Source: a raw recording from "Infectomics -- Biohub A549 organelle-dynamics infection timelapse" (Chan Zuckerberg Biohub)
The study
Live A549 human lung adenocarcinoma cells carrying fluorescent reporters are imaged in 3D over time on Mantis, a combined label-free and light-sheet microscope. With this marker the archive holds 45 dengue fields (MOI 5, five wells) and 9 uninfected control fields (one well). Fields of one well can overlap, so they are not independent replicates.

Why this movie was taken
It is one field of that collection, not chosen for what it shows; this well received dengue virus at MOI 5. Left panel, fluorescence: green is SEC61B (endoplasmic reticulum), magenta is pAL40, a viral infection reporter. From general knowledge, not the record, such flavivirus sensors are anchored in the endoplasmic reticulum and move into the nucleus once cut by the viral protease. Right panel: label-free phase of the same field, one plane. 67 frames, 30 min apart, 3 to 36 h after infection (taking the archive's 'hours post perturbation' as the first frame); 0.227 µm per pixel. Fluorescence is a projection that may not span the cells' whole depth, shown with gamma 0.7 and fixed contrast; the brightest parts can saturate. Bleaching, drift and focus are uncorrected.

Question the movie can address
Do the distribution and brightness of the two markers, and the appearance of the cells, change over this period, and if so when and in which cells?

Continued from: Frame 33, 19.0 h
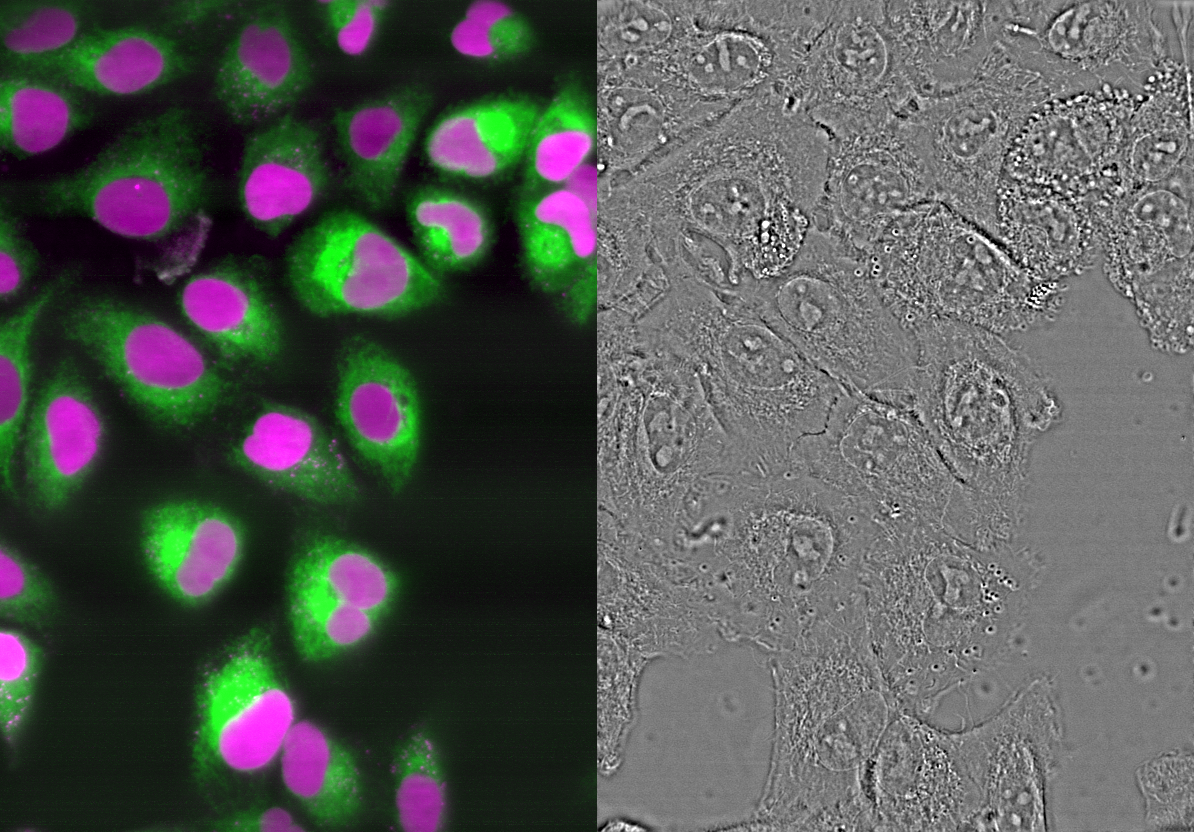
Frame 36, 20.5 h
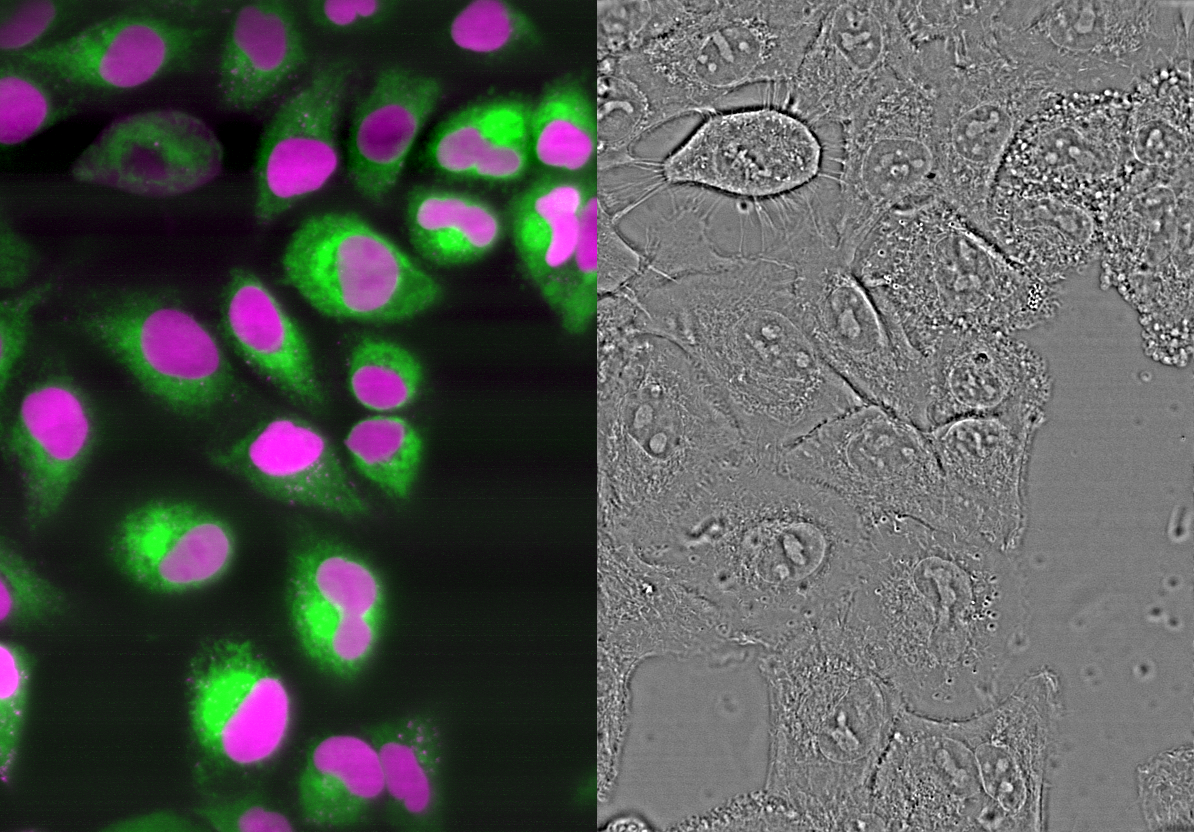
Cells carrying nuclear pAL40 are still completing mitosis, and these divisions add evidence that the sensor is no longer held on the ER. The cell at the free edge has a filled nucleus at 19.0 h. By 19.5 h its sensor has dispersed around dark, branching zones, probably condensed chromosomes. In the mitotic cytoplasm pAL40 reaches an outer rim that SEC61B does not, as expected for soluble, cut sensor. Two rounded daughters are present at 20.0 h, and both have refilled nuclei and begun respreading by 20.5 h. A broad cell at upper left follows, rounding on retraction fibres and losing its nuclear pool between 20.0 and 20.5 h.

The large SEC61B-bright cell's perinuclear ER mass loosens by 20.5 h as ER refills its outer cytoplasm. This partial reversal weakens my 19 h remodelling idea, favouring shape change. Yet its neighbour, an upper daughter of the earlier division, keeps dense ER pressed into an increasingly indented nucleus. No cell visibly dies.

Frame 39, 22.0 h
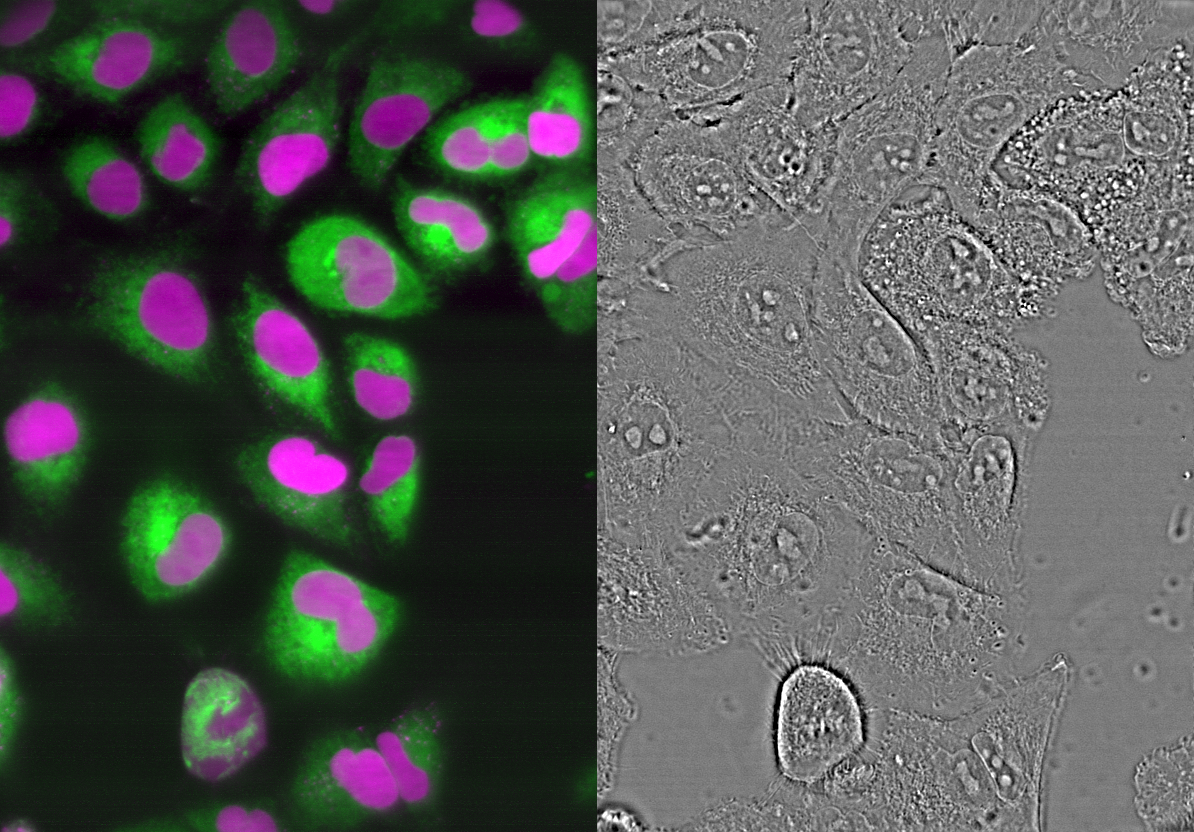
Dense perinuclear ER is still not stopping infected-type cells from dividing. The strongly pAL40-positive lower cell keeps a compact SEC61B mass against its filled nucleus through 21.5 h. By 22.0 h it has rounded on retraction fibres, its nuclear pool has dispersed, and the ER mass has opened into curved bands beside SEC61B-poor zones. This fits nuclear envelope breakdown and mitotic ER reorganisation; whether it will divide successfully is not yet visible.

The upper-left cell has split by 21.0 h. One daughter already concentrates sensor while the other lags; both nuclei are filled by 21.5 h, probably by re-import of cut sensor.

In the lobed-nucleus sister, SEC61B spreads from its dense juxtanuclear patch as the cell broadens, and the lobes fold closer together. Its non-lobed sister loosens its ER less. These reversals favour shape-dependent ER packing over stable viral remodelling, though they cannot exclude replication membranes within it. No cell visibly dies.

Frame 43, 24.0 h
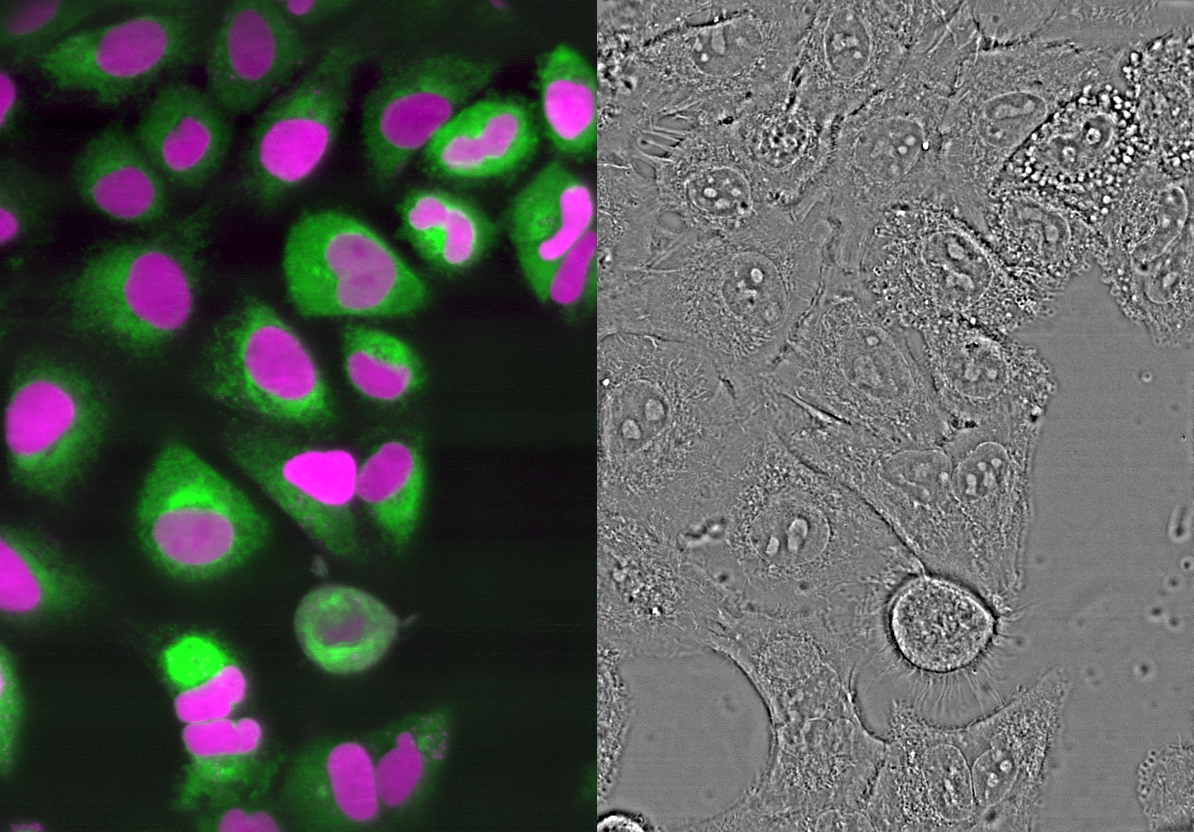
Infected-type cells not only divide but cycle again. The lobed-nucleus sister, born at about 6 h, keeps a filled nucleus with its lobes pressed together through 23.5 h. By 24.0 h it has rounded on retraction fibres, with pAL40 dispersed and SEC61B excluded from the centre, probably by chromosomes. It reaches its second mitosis about 18 h after the first, so neither its odd nucleus nor its rising nuclear sensor has stopped the cycle.

The lower cell completes the division left open at 22 h. Its daughters are rounded at 22.5 h, already concentrating pAL40 in re-forming nuclei. The upper one also extends a process rich in pAL40 but poor in SEC61B, as expected for soluble, cut sensor. By 23.0 h both are flat with filled nuclei. Dense ER returns beside each: the lower daughter's spreads by 24.0 h, while the upper's stays compact. Ordinary post-mitotic ER packing could explain both, but the upper's persistence leaves viral remodelling possible. No cell visibly dies.

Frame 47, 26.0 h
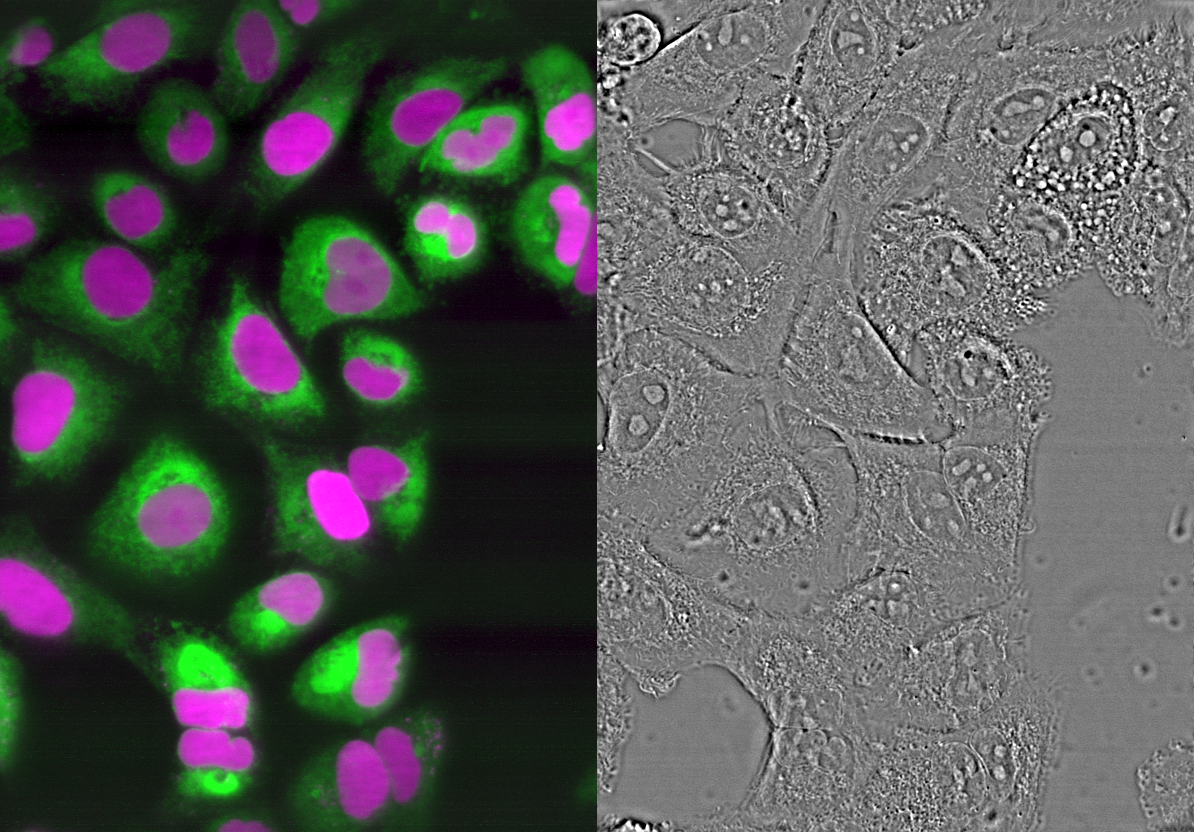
The lobed-nucleus sister completes its second division, so neither its misshapen nucleus nor its imported sensor prevents chromosome separation. By 24.5 h it is two flattened daughters, both already with pAL40-filled nuclei. The lower one's sensor sits in two touching compartments that become one creased nucleus by 25.0 h, probably lobes unfolding; a folded nucleus seems to have passed to at least this daughter.

ER packing follows division rather than accompanying it. SEC61B is spread through both daughters at 24.5 h, then gathers into a dense mass beside each nucleus by 25.0–25.5 h. The earlier lower pair behaves variably: the lower daughter, whose ER I saw loosen at 24 h, regathers it into a small bright patch. The undivided non-lobed sister goes the other way, opening its crescent into a ring by 26.0 h. Such fluctuation means the masses are not fixed structures. Yet compact SEC61B patches remain about as numerous here as at 19 h and are several times rarer in the uninfected fields at this hour, so infection probably promotes this packing even though each mass can loosen.

At 26.0 h a rounded cell with compact sensor appears at the upper-left corner; new daughter or dying cell is undecided.

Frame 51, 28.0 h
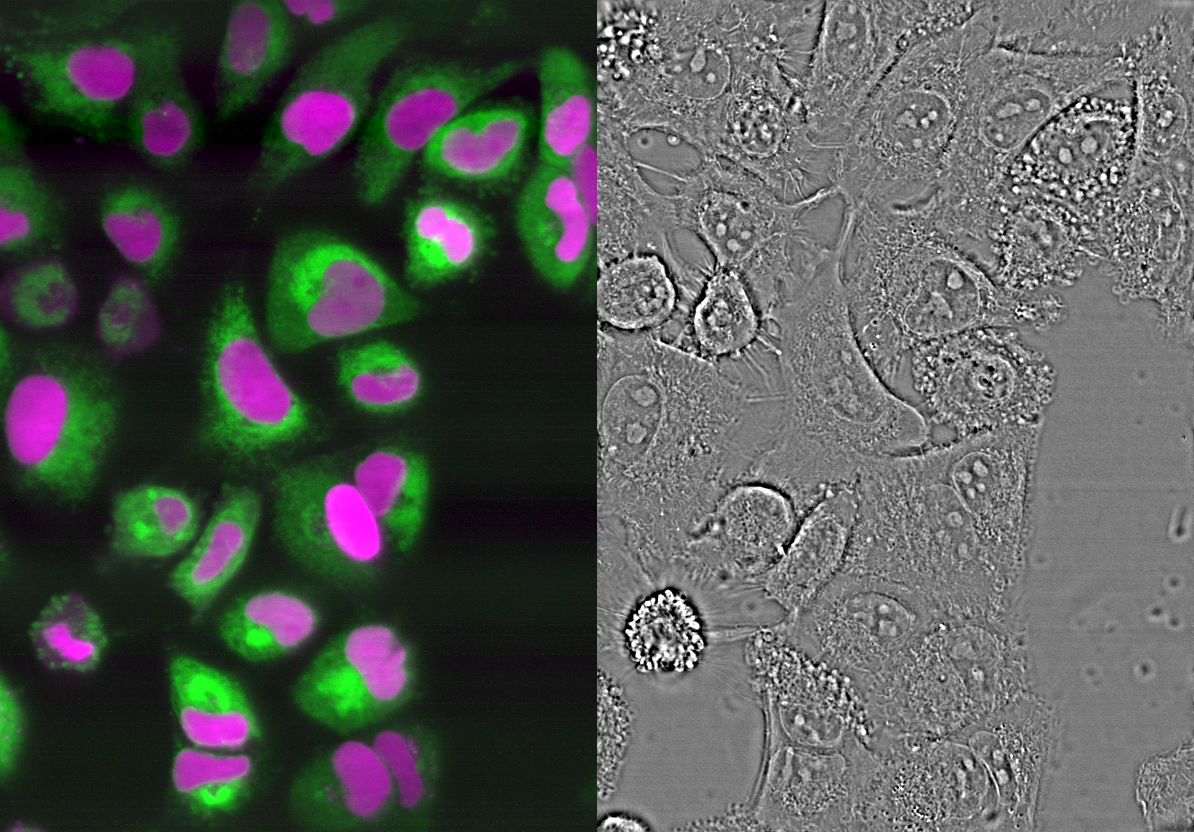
The first clear cell death in this field comes from a strongly pAL40-positive cell at lower left. It is still flat with a smooth, filled nucleus at 27.0 h. By 27.5 h it has pulled in and is blebbing, and by 28.0 h it is a shrunken ball whose SEC61B has broken into peripheral blobs. Unlike a mitotic cell, it does not disperse its sensor, which stays in a compacting, irregular nucleus. That fits apoptosis, probably virus-induced, though light damage or background death could do the same. Equally bright neighbours look healthy, so nuclear pAL40 alone does not predict death. The corner cell that rounded at 26.0 h may be dying too: its fluorescence has gone by 26.5 h, and a bubbled body lies there from 27.5 h.

Division continues alongside. The non-lobed sister, born at about 6 h, rounds by 27.0 h, with SEC61B in bright aggregates around marker-poor chromosomes, and gives two daughters with refilled nuclei by 28.0 h. Its second mitosis comes about 21 h after the first, some 3 h behind its lobed sister, so its late nuclear sensor did not stop it cycling. A cell at upper left goes from filled nucleus at 27.0 h to an apparent anaphase at 27.5 h and two rounded daughters at 28.0 h, their sensor still dispersed.

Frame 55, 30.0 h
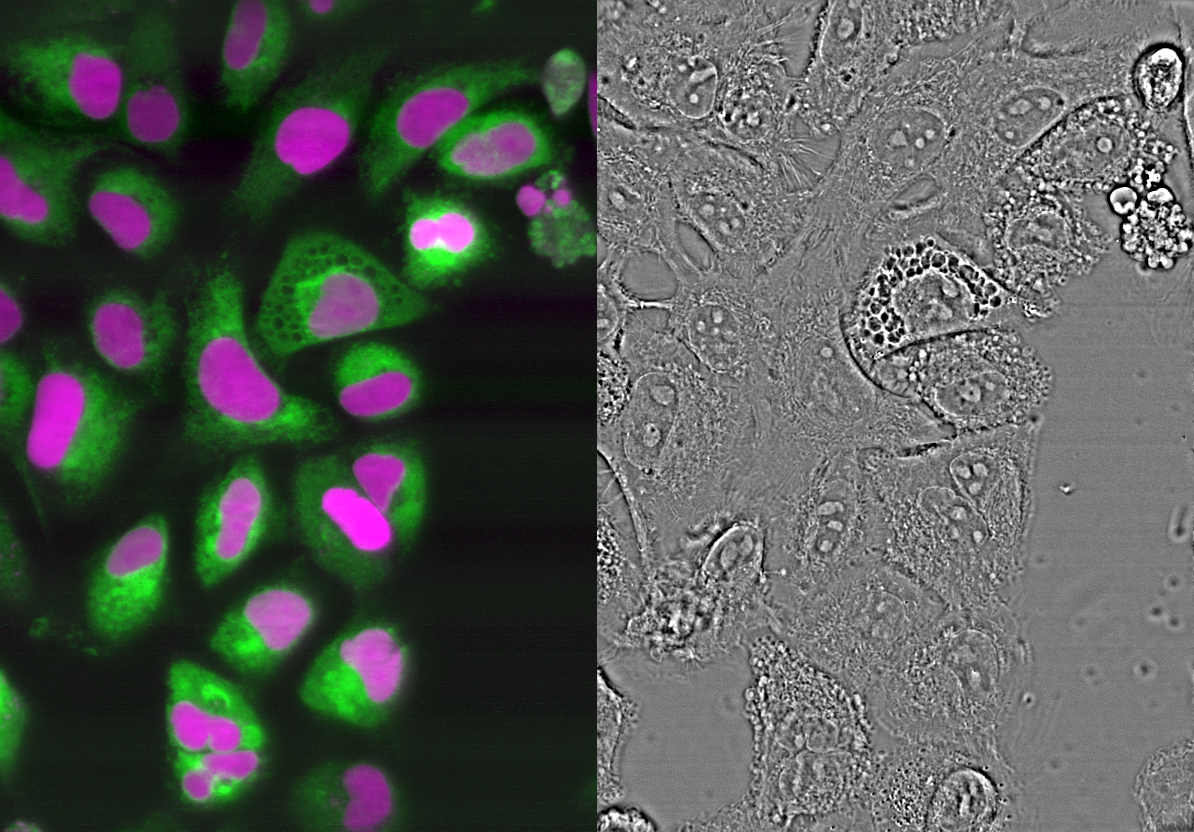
Injury is spreading through pAL40-positive cells, in at least two forms. At the right edge, one cell with a filled nucleus at 28.0 h is blebbing by 28.5 h with SEC61B in blobs. By 30.0 h a second blebbing body beside the free edge, probably its neighbour that was still intact at 29.0 h, holds pAL40 in separate round bodies, as expected for apoptotic nuclear fragments. The cell that died at 28 h loses its compact pAL40 by 28.5 h and collapses to debris, suggesting membrane rupture.

A broad SEC61B-rich cell instead fills with vacuoles from 29.0 h, which enlarge while its nucleus stays filled. SEC61B runs between them but not inside, so they could be swollen endolysosomes or dilated ER; neither is proven viral.

In the lower adjoining pair, nuclei deepen into several lobes separated by ER. The cells stay attached without blebbing, so this is probably distortion rather than apoptosis. The upper-left daughters, however, refill their nuclei by 28.5 h and respread.

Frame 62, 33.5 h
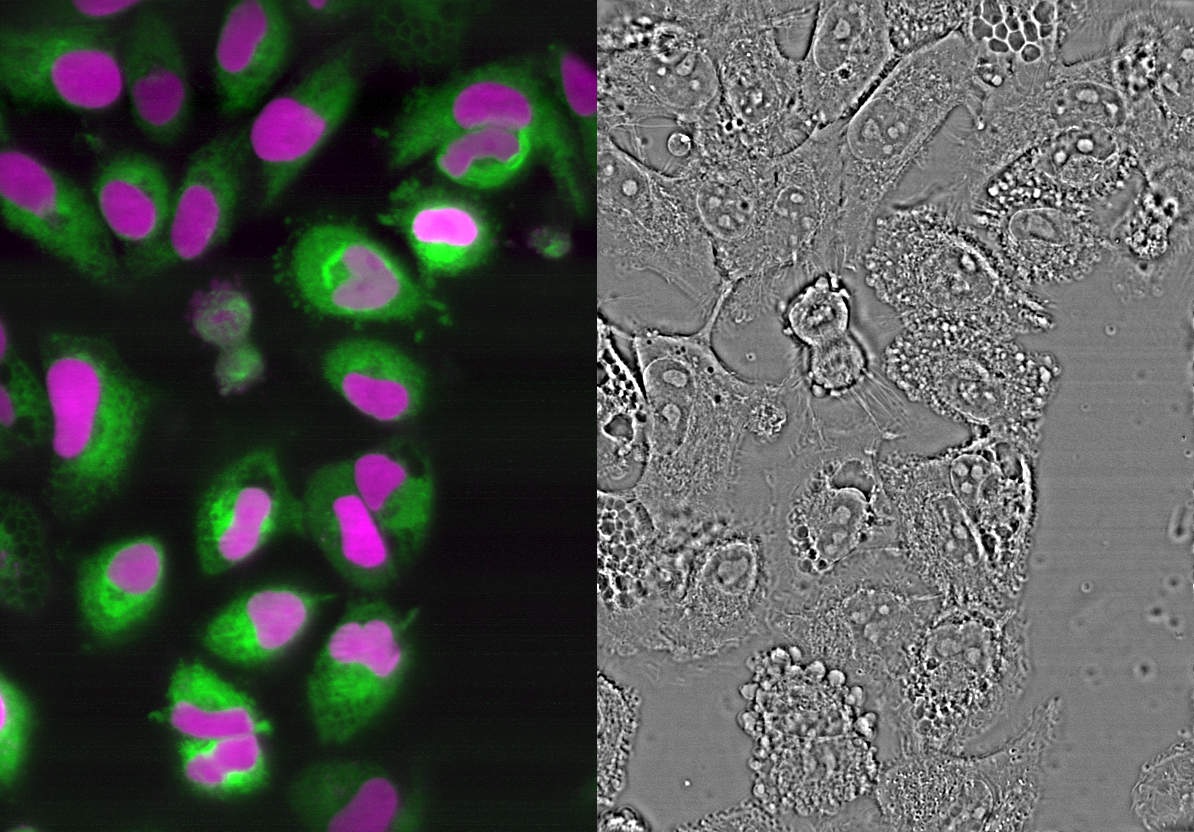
Vacuolation proves reversible in at least one cell, so it is not simply a step toward death. The broad vacuole-filled cell shrinks its vacuoles by 31.0 h and has lost most by 32.0 h, keeping a filled nucleus. Dense SEC61B then settles into its deepening nuclear indentation and its margin becomes beaded. Meanwhile other cells vacuolate, including one at the free edge from about 31.5 h, a small central one from about 32.5 h and honeycombed cells at the left and top edges. This suggests transient swelling of endolysosomes or ER. No such honeycombing appears in the uninfected fields under the same imaging, while vacuolated cells occur in other infected wells, so infection is a likelier cause than light or medium alone, though the route is unknown.

The spindle-shaped cell enters mitosis. Its filled nucleus is intact at 32.5 h. By 33.0 h pAL40 has spread through an angular, only partly rounded cytoplasm around a dimmer central zone, and by 33.5 h the cell is a constricted dumbbell on retraction fibres, as in cytokinesis. Its surface blebs, but dividing uninfected cells bleb the same way, so blebbing alone does not mark death here.

The lower multilobed pair, which I called non-blebbing at 30 h, now bulges with large surface blebs, so injury is likelier, though its nuclei hold their sensor.

